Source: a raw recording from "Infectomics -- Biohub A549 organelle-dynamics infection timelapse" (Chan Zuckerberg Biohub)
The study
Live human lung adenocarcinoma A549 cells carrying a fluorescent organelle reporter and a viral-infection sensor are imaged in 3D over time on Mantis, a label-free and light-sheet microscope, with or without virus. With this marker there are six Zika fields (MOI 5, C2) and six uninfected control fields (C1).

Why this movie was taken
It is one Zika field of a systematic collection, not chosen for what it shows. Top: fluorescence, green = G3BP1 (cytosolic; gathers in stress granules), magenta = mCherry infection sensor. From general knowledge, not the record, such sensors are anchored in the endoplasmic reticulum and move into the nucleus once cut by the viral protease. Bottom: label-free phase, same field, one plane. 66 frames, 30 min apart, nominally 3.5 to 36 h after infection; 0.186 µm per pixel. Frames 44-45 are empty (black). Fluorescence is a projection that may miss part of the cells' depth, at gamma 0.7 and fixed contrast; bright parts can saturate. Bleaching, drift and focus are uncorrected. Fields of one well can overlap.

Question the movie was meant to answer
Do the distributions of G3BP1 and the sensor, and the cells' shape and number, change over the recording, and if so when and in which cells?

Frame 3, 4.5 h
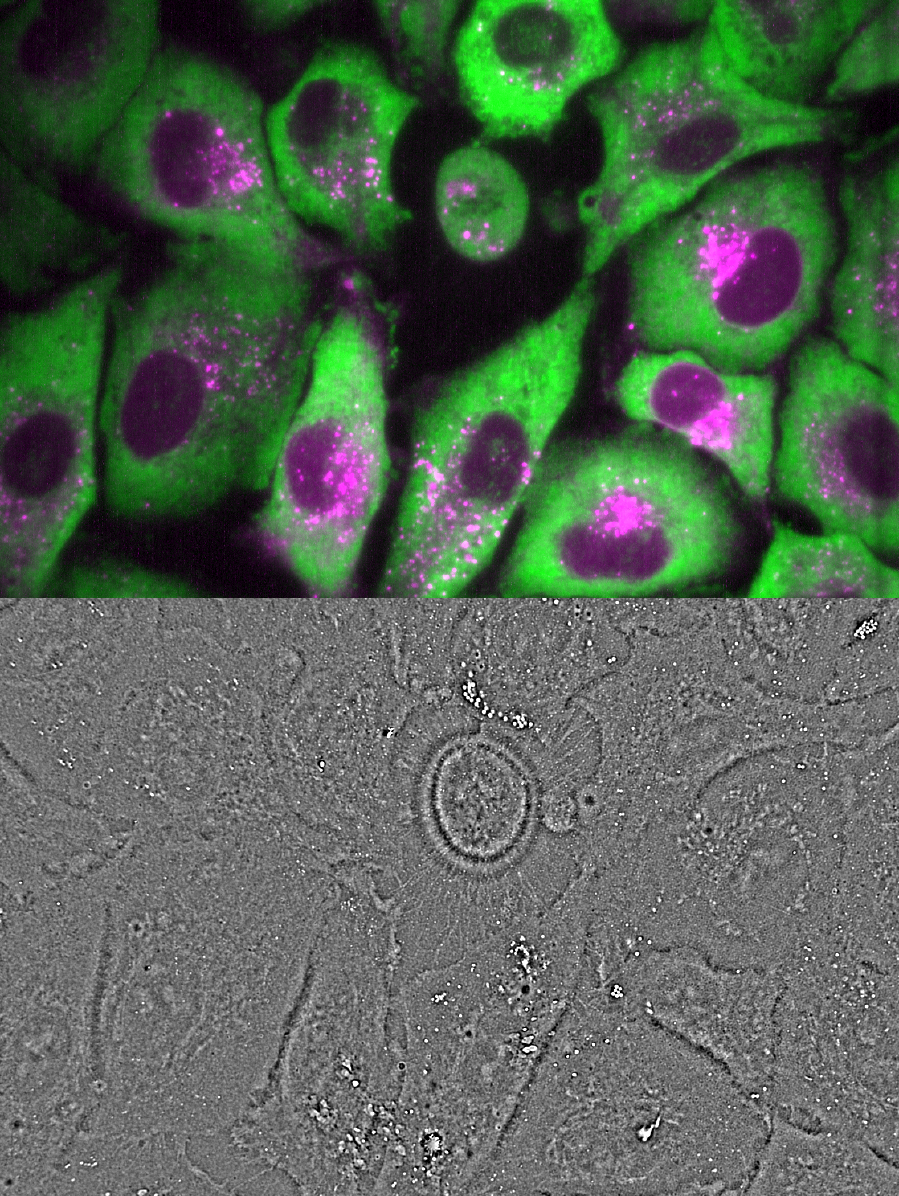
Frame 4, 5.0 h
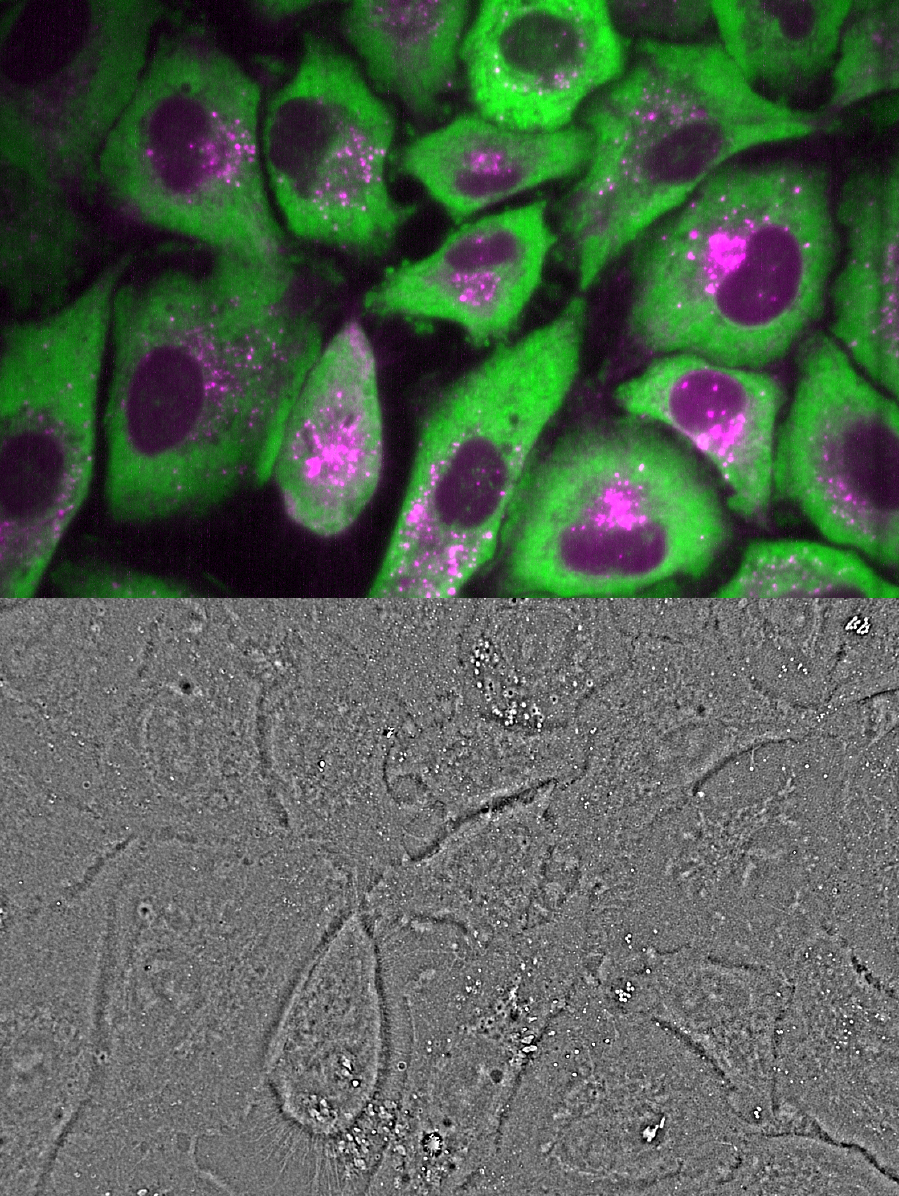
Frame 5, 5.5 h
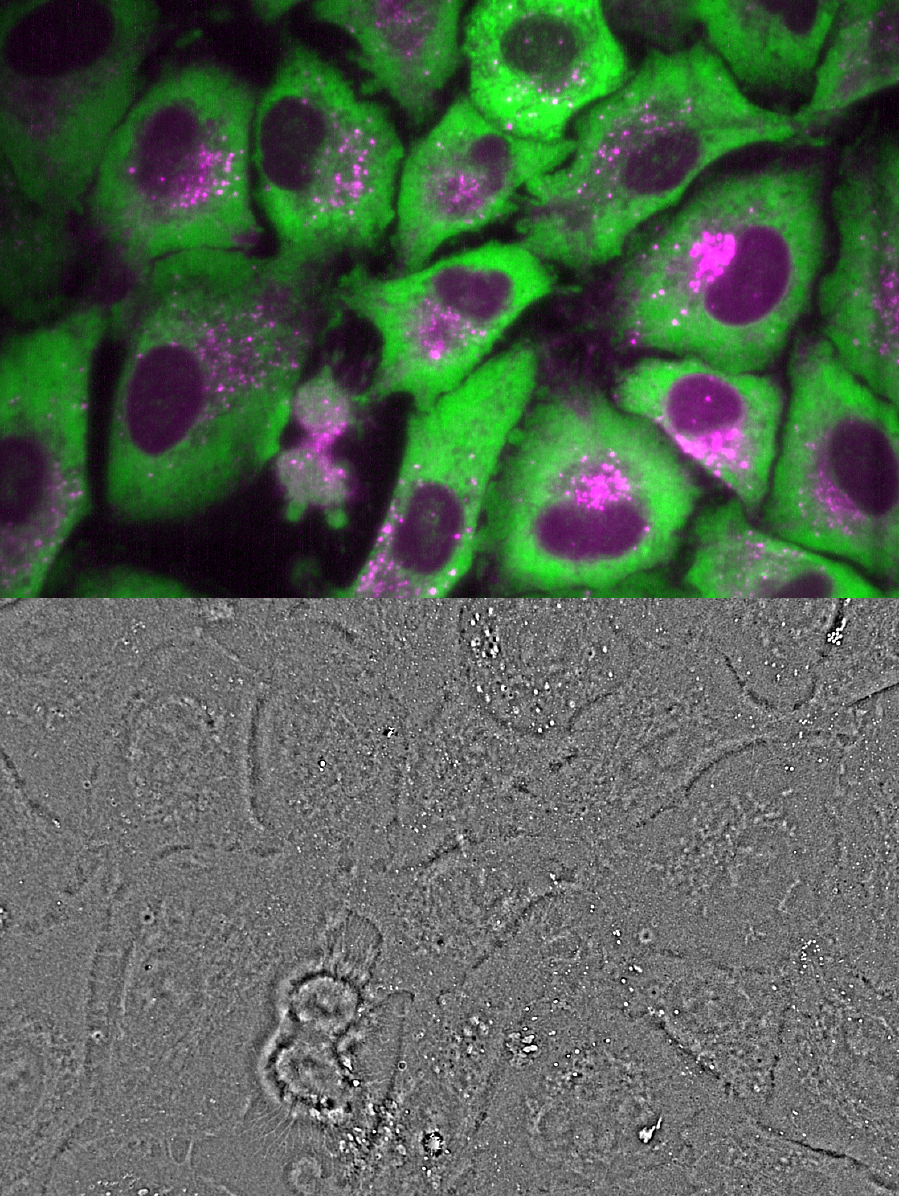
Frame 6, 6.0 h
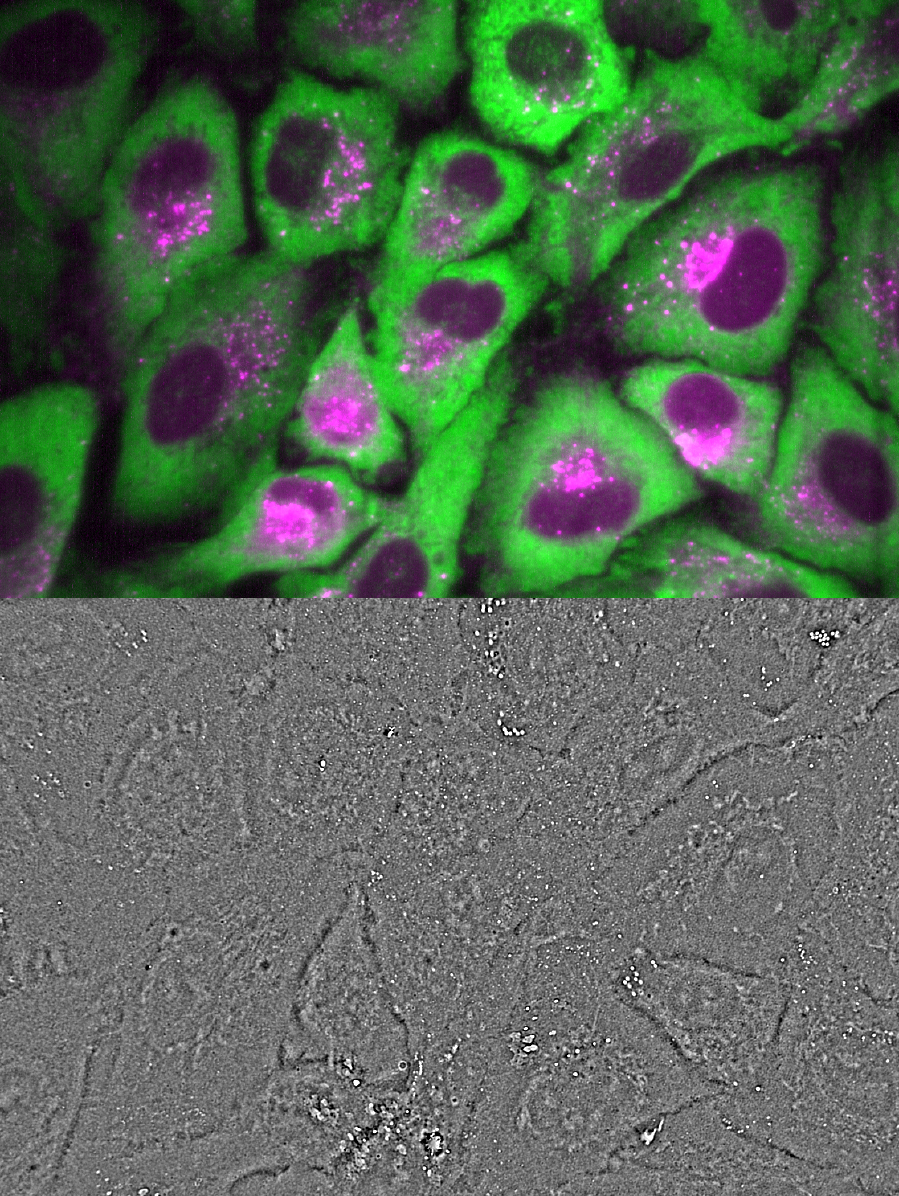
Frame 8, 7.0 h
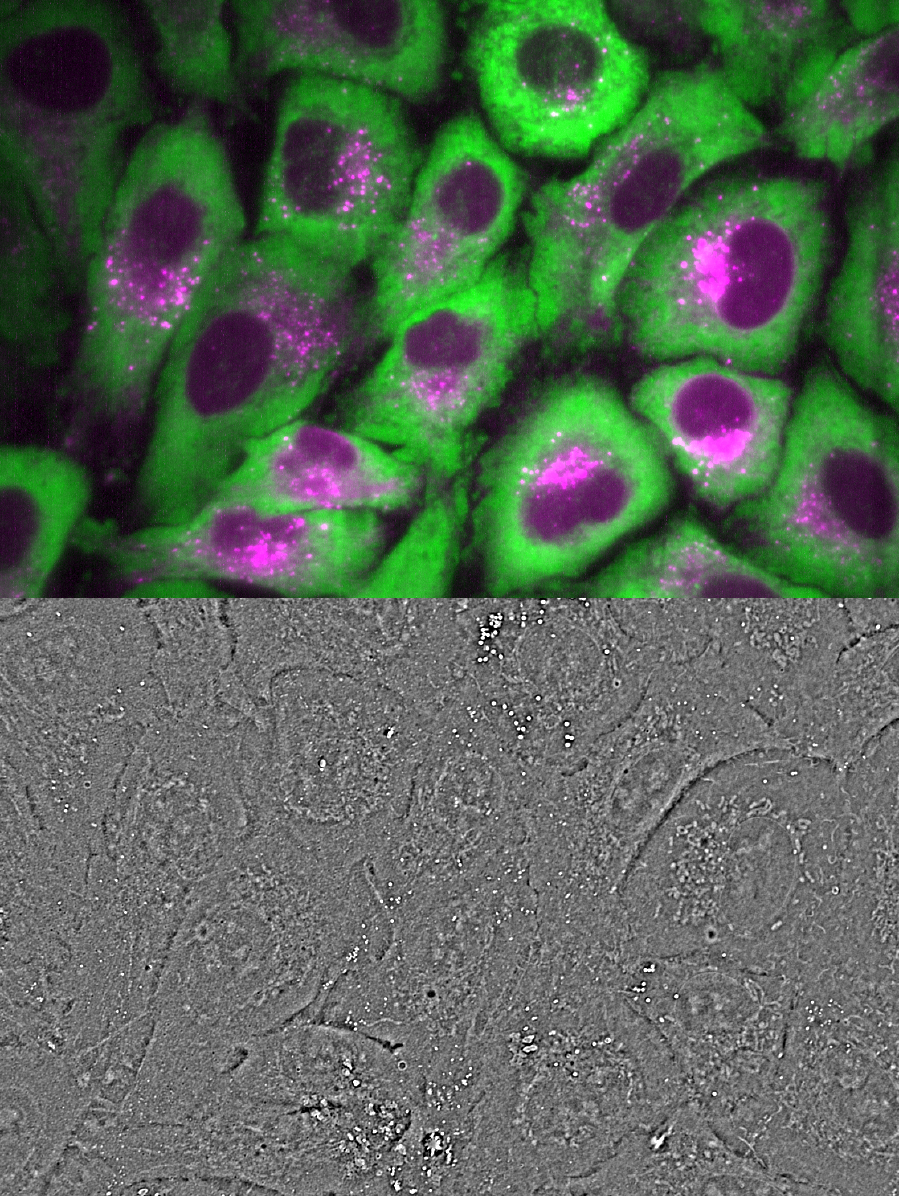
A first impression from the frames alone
Sister cells share sensor state, and often its timing. Seen in frames: the upper elongated cell and the cell left of lower centre trace back to the division at 5.0 h. Both gain nuclear sensor before 17.5 h and both open cavities at about 30-32 h. The lower-central sisters both stay near baseline to 36 h, although the upper one lies among sensor-positive cells. The lower-right puncta-rich sisters both rise late, at about 30 and 32 h, after their mother divided at baseline. Inference: the pace of infection may be set in the mother, by entered virus, sub-threshold replication or heritable permissiveness, rather than drawn independently in each cell. For the lower-right pair, second-round infection of two adjacent cells is an alternative. Sisters also sit together and inherit similar sensor levels, so position and reporter dose are confounders.

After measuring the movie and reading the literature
Sister cells often, not always, match in infection
In one well of virus-exposed cells, 11 of 14 pairs of sister cells ended in the same infection-sensor state by an automatic threshold (9 of 14 if two weakly supported pairs are left out), but unrelated neighbours also matched in about half to two thirds of cases, and in two clear pairs one sister became infected while the other did not.

When a virus-exposed cell divides before its sensor moves, do its daughters follow one clock or two? Some limits first. All Zika fields are one well. Virus dose in the mother and second-round spread cannot be tested here, and sisters in uninfected fields were not compared. Against the nearest non-sister neighbours the excess of agreement in final state is not significant: 11 of 14 sister pairs against 33 of 55 (p=0.16).

In the main movie the lineages are as the first reader described. The sisters born at 5 h turn positive at 14 and 16 h and open cavities at about 30 and 32 h. The sisters born at 11 h never rise. The lower-right sisters rise late, about 2.5 h apart. But three unrelated neighbours of the first pair rise at 14, 14 and 15 h. Two of the five named pairs came from mothers that were already positive and say nothing about timing; in one of them a sister breaks up by about 29 h while the other is still there at 36 h.

Over five fields, 14 pairs had a baseline mother. Eleven agreed by threshold, nine firmly. Looser neighbour sets agree less often than sisters (72/136, p=0.057; sensor-matched 33/67, p=0.04), with p from 0.01 to 0.32 depending on threshold and set. In the five pairs that joined the first wave, onsets differed by 0-2 h, mean 1.0 h. Neighbours of the same cells differed by 2.2 h on average (p=0.045; 0.067 with sensor levels matched), yet half of them were also within 2 h. Across definitions these p values run from <0.001 to 0.093, uncorrected and optimistic because neighbour pairs share cells. Projection, puncta and saturation could shift an onset by about the size of this effect.

Two pairs clearly break the rule. In other5, one of two touching sisters born at about 18 h rises from 30 h with G3BP1 granules while the other stays dark. In other3, a pair born at about 7 h splits at about 17 h. Two of 14 is enough to reject the view that the mother fixes the outcome in every case.

What is seen is a common wave of onset, with sisters perhaps somewhat closer than neighbours. Why is untested. Virus already in the mother at MOI 5 is the simplest inference; position, sensor level, second-round infection and heritable permissiveness remain open. Lasting susceptibility differences between A549 clones are reported for adenovirus (PMC11542551). What remains new is only the sister-by-sister timing and discordance with a Zika sensor, seen in one well. The record has no paper.

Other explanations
1. Field-wide synchrony only. For: main-movie neighbours 2, 3 and 13 rise at 14-15 h with the 16/23 sisters; 8 of 16 neighbour pairs are within 2 h. Against: mean sister gap is smaller than the neighbour mean under all four onset definitions. About 35% as the full explanation.
2. Shared position or second-round spread. For: 6/55 rises at 32.5/35 h beside a cell that broke up around 30 h (frames 53-55). Not testable. About 60% for this pair.
3. Shared reporter level. Sisters inherit similar sensor, and fold-change onset depends on it. Level matching leaves p=0.067 (0.024-0.093 in two other definitions). About 20% as the main cause.
4. Heritable permissiveness. Compatible with negative pairs 31/9, 25/27 and 2/20; not separable from virus dose. About 20%.
5. For the discordant pairs: unequal partition of few genomes, or later infection of one daughter. Cannot tell.
6. Measurement. The projection adds cytoplasm and puncta above or below the nucleus to nuclear signal, differently in rounded and flat cells; bright nuclei saturate (18, 21 and 13 in other3 reach 0.93-1.0), which can make peak levels look alike; two blank frames (25-25.5 h) do not touch the first wave. These could shift onset by perhaps an hour (inference), about the size of the sister effect. They cannot make the clear discordances. Tracking error is low for viewed pairs.

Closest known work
PMC11542551 (opened, passages only; the only paper opened): A549 clones differ in adenovirus E1A expression more than technical noise, and the state persists at least 9 weeks. Same: cell line, and related cells share susceptibility. Differs: DNA virus, clonal populations infected after growing up, no live sister tracking, no timing. Left as new: sister-by-sister timing and discordance for a Zika sensor after division, in one well, weakly powered.
Abstracts only, not opened:
PMC6418128: sister mouse ES cells have correlated, synchronous transcription; no virus.
PMC6039982: A549 pedigrees correlate under a toxin; no virus.
PMC5671993: HSV-1 onset varies by more than 3 h between cells; no lineage.
PMC8100109: single-cell poliovirus kinetics; no sisters.
PMC9640912 and PMC12336820: live flavivirus protease reporters; lineage not mentioned.
No paper found comparing flavivirus sensor timing in sisters; the search covers titles and abstracts of open papers only.

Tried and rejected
- Segmentation on red/green ratio alone: puncta merged with nuclei; replaced by puncta masking.
- The 17.5 h and elongated 24.5 h pairs in main: not evidence on timing, mothers already positive.
- other5 21/18: excluded, no pre-rise baseline; one track rose to 0.32 and the other stayed near 0.20, so it could be a further disagreement. other4 green-only sisters: excluded, no visible sensor. Pairs born late not scored, except 6/55 and 4/34.
- Pairs were chosen by eye from those that could be tracked, so selection is possible; state was not scored blind to lineage.
- Field overlap by phase correlation: no convincing shared area beyond possible 4% edge strips.
- Bleaching uncorrected; negative cells drift down, which changes fold-based calls late in the film.
- Not run: sister comparison in uninfected fields; sixth Zika field (not listed).

